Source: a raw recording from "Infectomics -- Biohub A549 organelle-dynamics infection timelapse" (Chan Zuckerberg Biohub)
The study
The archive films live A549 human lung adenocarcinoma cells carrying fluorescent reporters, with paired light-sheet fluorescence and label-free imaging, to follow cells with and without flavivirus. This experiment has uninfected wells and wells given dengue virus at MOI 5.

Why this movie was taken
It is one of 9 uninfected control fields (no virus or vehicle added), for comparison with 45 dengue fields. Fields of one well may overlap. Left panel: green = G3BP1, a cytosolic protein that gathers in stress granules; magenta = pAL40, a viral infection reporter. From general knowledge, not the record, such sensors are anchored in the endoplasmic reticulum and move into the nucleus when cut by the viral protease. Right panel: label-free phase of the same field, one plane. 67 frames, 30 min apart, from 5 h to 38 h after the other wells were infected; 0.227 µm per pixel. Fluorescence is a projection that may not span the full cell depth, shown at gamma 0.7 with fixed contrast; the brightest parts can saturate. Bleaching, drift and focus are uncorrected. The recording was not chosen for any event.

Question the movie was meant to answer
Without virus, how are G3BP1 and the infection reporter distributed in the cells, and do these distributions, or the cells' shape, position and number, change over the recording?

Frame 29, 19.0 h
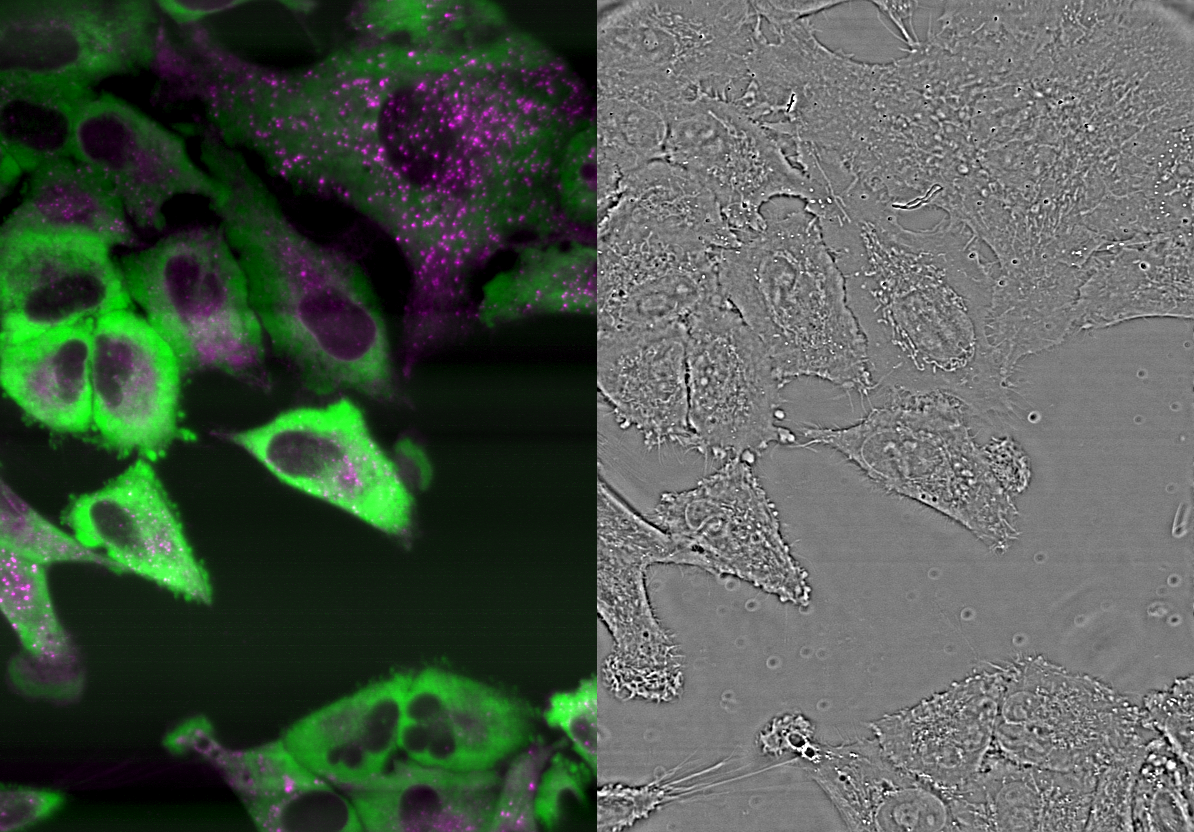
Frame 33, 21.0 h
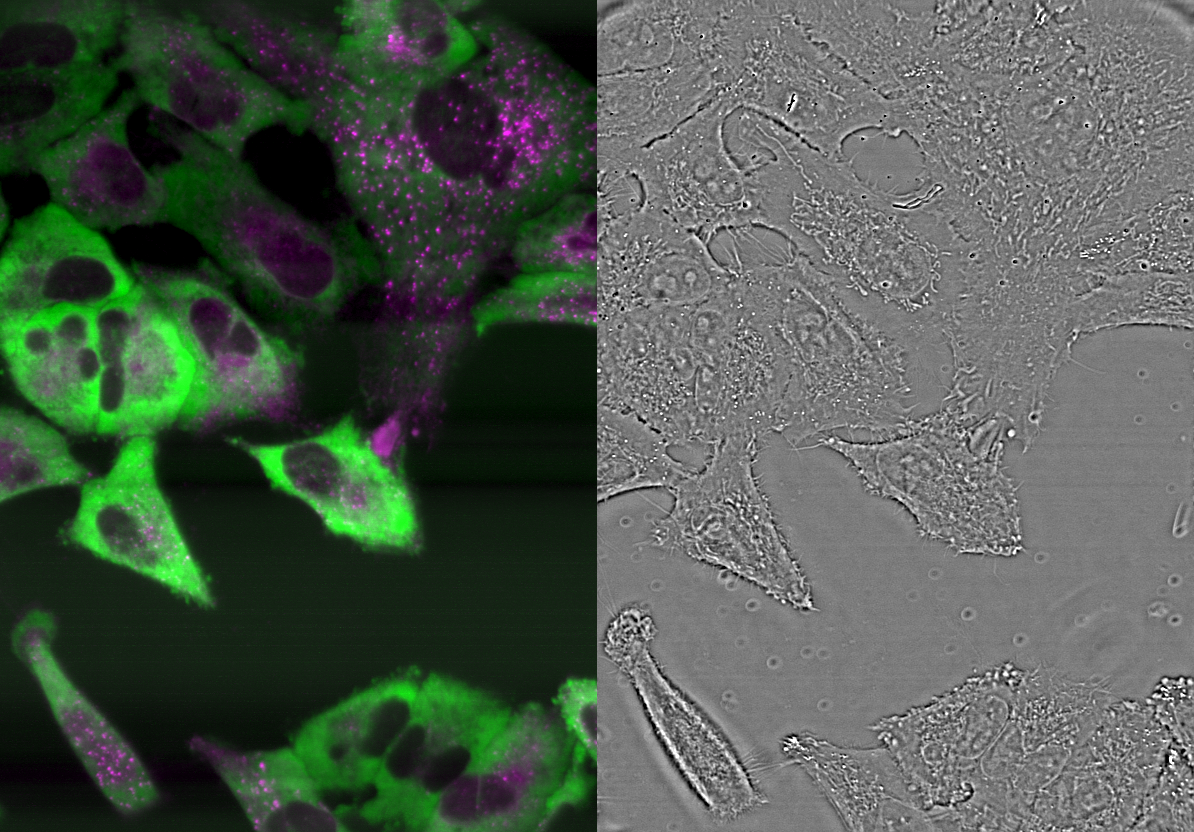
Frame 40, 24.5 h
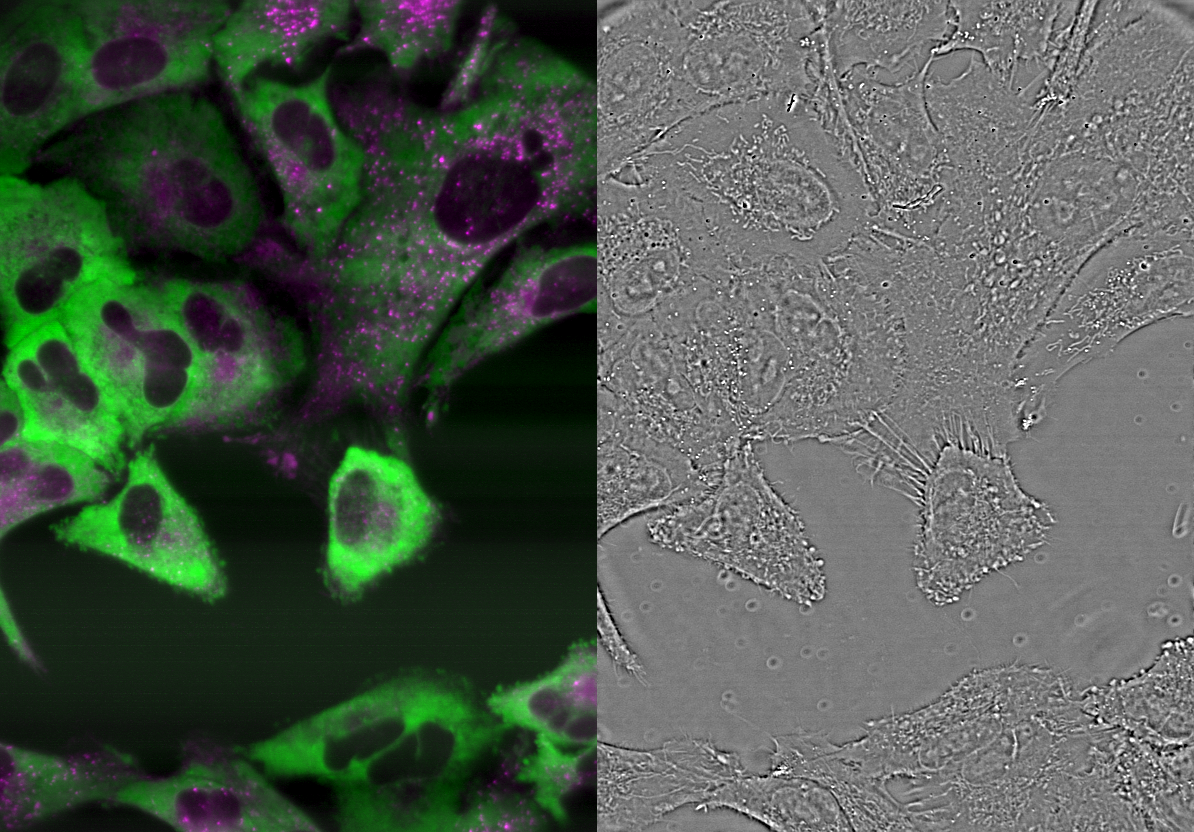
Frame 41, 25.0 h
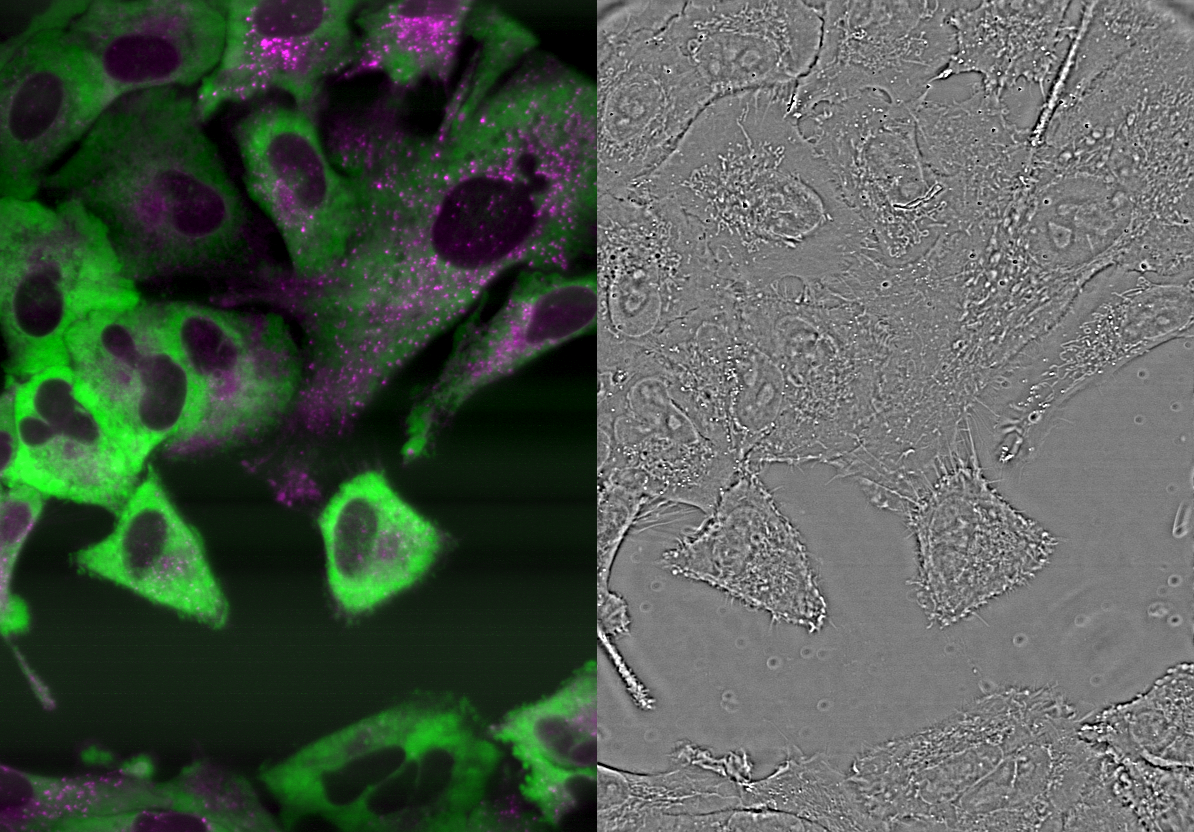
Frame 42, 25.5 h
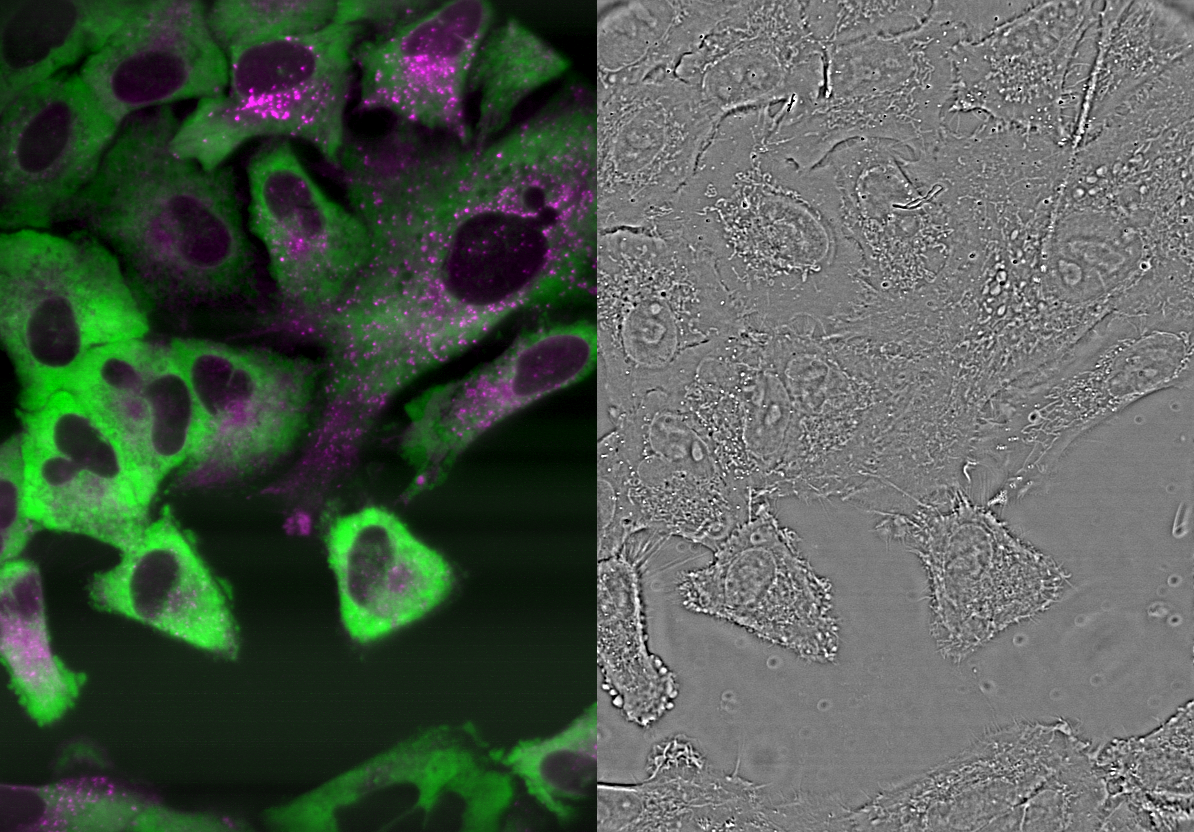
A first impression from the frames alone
Separate nuclear compartments after mitosis seem to consolidate into one lobed nucleus over about 8 h. At 20-21.5 h this daughter shows about three small, round G3BP1-free compartments set well apart. They draw together into a clover by 22.5-24.5 h, and by 27.5-28.5 h look like one larger nucleus with a cleft and a small side lobe. Micronuclei usually persist as separate bodies through interphase, so gathering or joining of nuclear envelopes in interphase would be notable. Lobes already joined out of view, then rotating or re-expanding, are the main alternative. The sister's nucleus goes from bar to dumbbell to cleft over the same hours.

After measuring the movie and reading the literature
Nuclear lobes gather into one after division
After an uninfected lung cancer cell divided, one daughter's nucleus looked like three separate balls for about three hours and then gathered into one lobed body; seven of nine such nuclei picked by eye did this at least for a time, but the images cannot show whether the balls were ever truly separate.

The decisive test is missing: nothing here marks the nuclear envelope or chromatin, no z-stack is available, and the brightness test that could be run did not discriminate. What follows separates the visible change from its cause.

G3BP1 is cytosolic, so nuclei appear as dark holes. An uninfected A549 cell is in anaphase at frame 28 and has two daughters at frame 29. The first reader's description of the left daughter is correct. At frames 32-38 it shows three round compartments 6-13 µm apart; by 39-41 they have drawn together, and at 42-49 there is one larger body with a cleft and side lobe. The darkest path from lobe B to C rises to 0.32 of cytoplasmic brightness at frame 33, falls to 0.03 at 39 and stays near zero; lobe A follows at 41-42.

Whether separate nuclei fused is another matter. At frames 30-31 B and C form one bar that only later looks split. Two nuclei in field_A_1_001000 likewise look single, then split, then single. I infer one flexible nucleus with necks that are thin or out of the projection, at about 70%. Against this, lobe A is apart from frame 30, phase shows C almost closed, and the sister shows apparently separate parts at several frames. Lobe saddles at frames 31-38 (0.14-0.36) overlap those between nuclei of different cells (0.22-0.46), and grey perinuclear cytoplasm is also partly dark. Continuity before frame 39 is therefore untested.

Among nine lobed nuclei picked by eye in three control fields, seven reached one visible body at least for a time, one was unclear and one kept two or three compartments to frame 46. Only two were measured, one close to saturation. The sister was lobed again by frames 50-53, so joining is not always lasting. The fields share one well and no divisions were counted, so I claim no frequency, nothing about A549 cells in general and no comparison with dengue.

The projection could have produced part of this: if it misses some depth, a nucleus joined above or below would look like separate balls, and rotation would seem to join them. Gamma was removed for measurement; no repeated frame was found.

The record has no paper. The nearest paper opened, PMC9302971, shows lobed daughter nuclei in KIF22 mutants and in 6% of control divisions. What remains is the hour-scale gathering in a few unperturbed cells, probably ordinary remodelling after division. The original z-stacks would be the quickest check, lobe A first.

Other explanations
1. Separate post-mitotic nuclei whose envelopes fuse in interphase: about 10%. For: lobes 6-13 µm apart, saddles as high as between cells. Against: B and C came from one bar; 3 of 9 nuclei looked single, then split, then single. A small round body beside a nucleus in 001000 stays distinct through frames 28-49, so apparent joining is not universal.
2. Separate nuclei that only crowd together, two envelopes remaining: about 10%. For: a cleft beside A persists (straight-line A-B 0.12-0.40 at frames 39-46); one cell keeps two or three compartments to frame 46. Against: B-C falls to 0.01-0.06 with no visible septum.
3. Rotation, focus or limited projection depth with little real change: about 10%. For: unknown depth, 30-min frames, moving cells. Against: approach over hours, with changing phase outlines. Likely contributes to cleft depth.
Virus is not a cause in this well: uninfected by the record.

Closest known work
Nearest opened: PMC9302971 (passages): KIF22-mutant HeLa and RPE1 daughters have lobed and fragmented nuclei that retain nuclear proteins; 6% of KIF22-GFP control divisions do. Same: lobed nuclei arise at division. Differs: mutation-driven, and the passages read do not follow lobes gathering. Left as new: only the hour-scale gathering in a few unperturbed A549 nuclei.
PMC7502055 (passages): HeLa H2B-GFP micronuclei mostly persist, a minority reincorporate at mitosis; mitosis after 'fusion of two nuclei' is counted as rare. Differs: etoposide, chromatin label, counting across mitosis.
PMC10308086 (passages): excess lamina area permits many shapes and smooths on spreading. Differs: folds, not spaced lobes.
PMC10822581 (not opened; abstract opening): toroidal nuclei as an instability marker.
PMC13761373 (not opened; abstract opening): blebs typically form within 12 h of mitotic exit.

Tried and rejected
Saddle as a test of continuity: not decisive, as different cells' nuclei overlap. Ray profiles from lobe C to the sister: 0.34-1.22 or none, unreliable. Automatic compartment counts: windows clipped the nuclei, numbers discarded, pictures only. Saddles for 001000: script error, not rerun. Division census and dengue comparison: not done. An earlier draft gave re-lobing at frames 50-53 to the index nucleus; it is clearest in the sister.

